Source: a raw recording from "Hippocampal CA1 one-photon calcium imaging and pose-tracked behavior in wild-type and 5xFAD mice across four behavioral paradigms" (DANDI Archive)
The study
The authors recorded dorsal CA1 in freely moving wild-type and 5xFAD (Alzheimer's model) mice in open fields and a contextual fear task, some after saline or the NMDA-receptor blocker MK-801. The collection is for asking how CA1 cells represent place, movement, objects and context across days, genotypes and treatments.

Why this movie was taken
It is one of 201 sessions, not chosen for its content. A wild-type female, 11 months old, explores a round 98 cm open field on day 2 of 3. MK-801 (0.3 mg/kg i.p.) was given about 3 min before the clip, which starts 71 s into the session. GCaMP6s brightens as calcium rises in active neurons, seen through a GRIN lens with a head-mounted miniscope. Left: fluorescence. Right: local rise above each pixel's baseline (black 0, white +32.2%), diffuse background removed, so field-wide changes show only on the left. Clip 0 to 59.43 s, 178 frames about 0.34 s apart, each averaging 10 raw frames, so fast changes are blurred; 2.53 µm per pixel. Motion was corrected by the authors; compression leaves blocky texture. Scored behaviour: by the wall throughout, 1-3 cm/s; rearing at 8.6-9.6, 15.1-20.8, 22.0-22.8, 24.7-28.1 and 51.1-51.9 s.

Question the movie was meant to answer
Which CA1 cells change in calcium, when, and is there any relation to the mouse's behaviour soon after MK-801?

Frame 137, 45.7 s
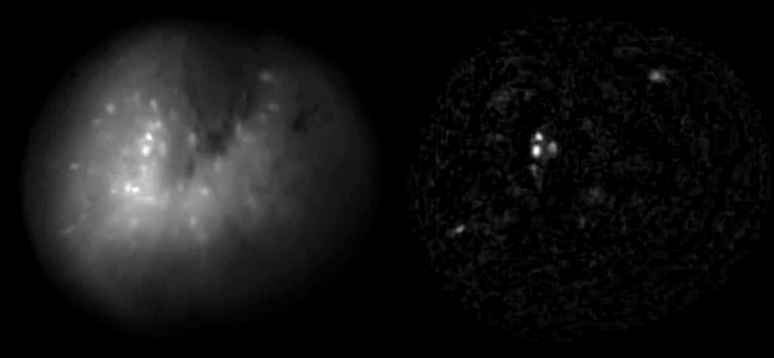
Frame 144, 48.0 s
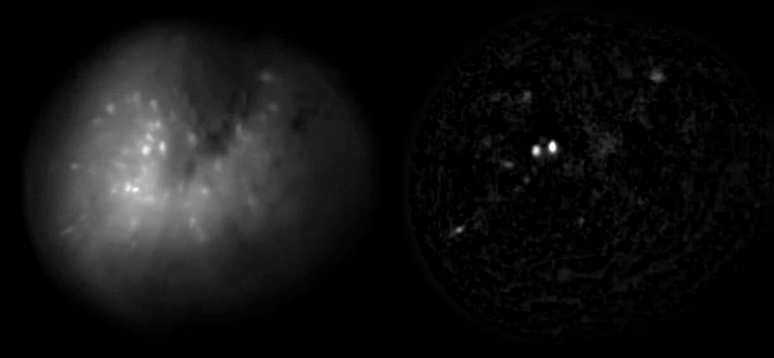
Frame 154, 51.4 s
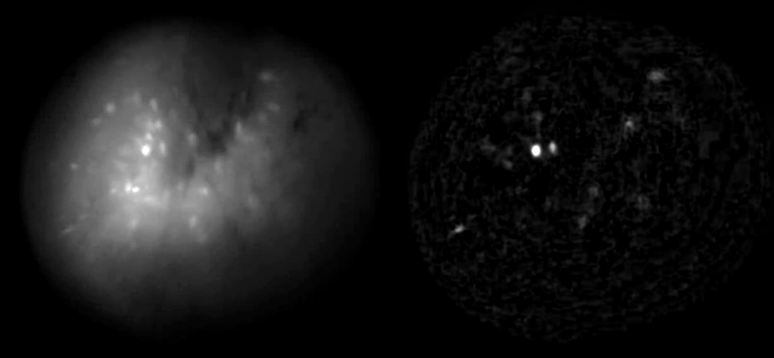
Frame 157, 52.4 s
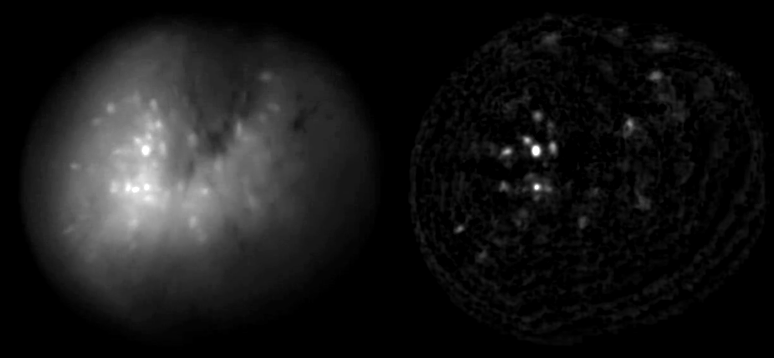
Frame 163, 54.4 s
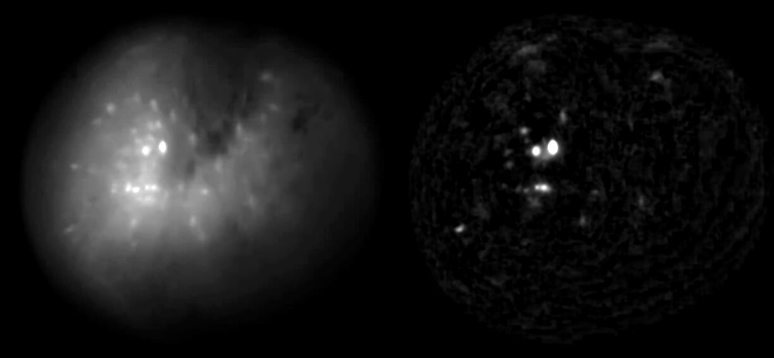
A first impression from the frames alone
Two adjacent CA1 neurons take the lead alternately, A-B-A-B, a few seconds apart. Seen: the former leader (A) surges at 42.0 s with the gap-side cell (B) nearly absent. B surges at 46.0 s and exceeds A, A steps up again by 48.7 s and exceeds B, and B surges at 53.1 s and exceeds A, then stays ahead to the end. Each surge comes while the other cell is level or falling, and the leads are about 4.0, 2.7 and 4.4 s apart. The notes describe each handover but not the alternating sequence. Known: CA1 pyramidal cells share basket-cell inhibition, and neighbouring place cells can have separate fields. Inference: reciprocal suppression through interneurons, adjacent place fields crossed back and forth, or two independent bursting cells could produce this. Only four surges are present, so chance is a serious alternative.

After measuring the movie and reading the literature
Two neighbouring neurons brighten in turn, probably chance
Two brain cells about 40 micrometres apart really did flare in turn (A, B, A, B), but such turn-taking is no commoner among neighbours here than chance predicts, and this clip does not show that either cell holds the other back.

What decides the mechanism could not be tested: there is no spike inference over the full session, no position trace, and no secure match of these cells to another recording. This report confirms a sequence of events and says only that chance is enough to explain it.

Seen. Two spots 43 µm apart beside the dark gap flare in turn: A 41.8 s, B 45.8, A 48.5, B 53.2, with steps of 86-140 display units against noise near 2. All 4 surges and all 3 changes of leader hold after using only unclipped pixels. The image does not move and the footprints do not overlap. The pattern reaches back: B flares at 20.0 s and A steps slightly at 16.3 s. Averaging, clipping and one-photon blur change sizes and slopes but not this order; choosing 59 s and one pair could create the regularity.

Is it unusual? Perfect alternation occurs in 1 of 6 near pairs here, with 0.9 expected (P=0.66), and exceeds chance in 0 of 5 other movies. Two bursts each alternate by luck one time in three, the five large bursts one in ten, all seven one in 35.

Does one cell hold back the other? Over 205 neighbour onsets in six movies, bright cells lost no more than at random times (P=0.44), while an injected 30% loss was detected. For A and B only two handovers are unclipped, and neither falls below trend. Several measurements lean the other way. The demixed A dips 5-8 units at B's onsets, though a silent B dips as much at A's onset. B's decay steepens after A48, though it also steepens after B20 without an A event. In this movie 8 of 10 near tests fall below trend (median P=0.006, count P=0.31), but distant pairs do too (105 of 152, P=0.013); the same mouse's undrugged movie leans similarly, 8 of 10. Weak suppression is therefore not excluded, only unsupported.

One loose end: 3 of 3 B bursts follow an A event by 3.8, 4.0 and 4.7 s. Uniform random times make this rare (0.05 expected among 61 pairs); shifts that keep each cell's intervals do not (P=0.16-0.25). It was noticed afterwards. Unscored small movements could drive both; scored rearing does not match.

The record says nothing about pair order and no source paper was found. The nearest opened paper finds neighbouring CA1 cells no more alike in tuning than distant ones (PMC12933062); feedback inhibition keeping CA1 sparse is known (PMC10928166); MK-801 has been reported to raise pairwise correlation (PMC11592077). I judge this a true but ordinary observation.

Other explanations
(1) Reciprocal suppression through shared interneurons, about 7%; untested as a mechanism. For: 3 of 3 changes of leader; items (a)-(c) above, weakly. Against: pooled null over 205 onsets with a working positive control; 0 of 2 clean handovers below trend; the same dip in a silent cell. Slow GCaMP6s decay hides pauses, and a cell that is already only decaying cannot show one.
(2) A common ~4 s sequence, or an unscored movement driving A then B, about 16%. For: 3 of 3 B bursts follow an A event by 3.8-4.7 s. Against: three repeats, post hoc, one A event small; scored rearing does not match (B20.0 late in a rear, B53.2 1.3 s after one, A41.8, B45.8 and A48.5 with none).
(3) Adjacent place fields crossed back and forth, about 5%. Against: mean 1 cm/s at the wall in 32-59 s. Position is not supplied, so untested.
(4) Motion, bleed-through, one cell split in two, or repeated frames, about 2%. Against: checks. Averaging 10 raw frames can blur onsets by about 0.3 s but cannot create leads of 2.7-4.7 s. Clipping and background subtraction distort sizes and decay slopes, not the onset order. One-photon projection mixes depths, so out-of-focus halo does produce the small dips. Excerpting 59 s from 12 min, and picking this pair by eye, could produce the apparent regularity.
(5) An MK-801 effect: not testable here (no pre-drug clip of this session).

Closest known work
Nearest: PMC12933062 (passages opened), two-photon CA1 in freely moving mice: firing fields of nearest neighbours are no more alike than those of distant cells. Same: neighbours behave independently. Differs: spatial tuning, not burst order; no drug. What is left as new: only this pair's order in one clip, which chance explains.
PMC10928166 (passages opened): silencing CA1 pyramidal output shows that feedback/lateral inhibition keeps local activity sparse; it cites Geiller 2022 and Rolotti 2022 (not opened). Same: the proposed mechanism. Differs: population silencing with electrophysiology.
PMC11592077 (passages opened): MK-801 0.2 mg/kg, CA1 calcium imaging, open field; lower fluorescence and HIGHER pairwise correlation. Same: drug, area, method. Differs: opposite sign, no event order.
PMC13400744 (passages opened): CA1 place cells follow small behavioural-state changes during immobility; relevant to rival 2. Differs: head-fixed mice, place-cell recording, not pair order.
PMC8775446 (passages opened): miniscope CA1 imaging on a track; no pair-order analysis in those passages.
PMC3964823 (abstract only): CA1 firing sequences in a learned task.

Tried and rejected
First event finder: gave a false B event at 55.1 s as pixels left saturation, hiding the pair's alternation; redone with a saturation guard. It also gave more alternating near pairs in the same mouse's other movie (6 of 13, about 0.21 expected), which the better finder did not keep (2 of 5, P=0.57).
My own earlier statement that A climbs 67 to 83 units after B46: withdrawn, because that window included A's next surge; the climb before it is 64.5 to 71. The climb after B53 (68 to 79) and the +7.8 at B53 are withdrawn because 26-29 of A's 37 pixels are clipped.
Ring control around B: contaminated by other active cells.
Matching cells to the same mouse's other movie: too uncertain.
B tied to field-wide brightening: B20 and B53 fall in bright periods (percentiles 92, 81) but B46 does not (22).

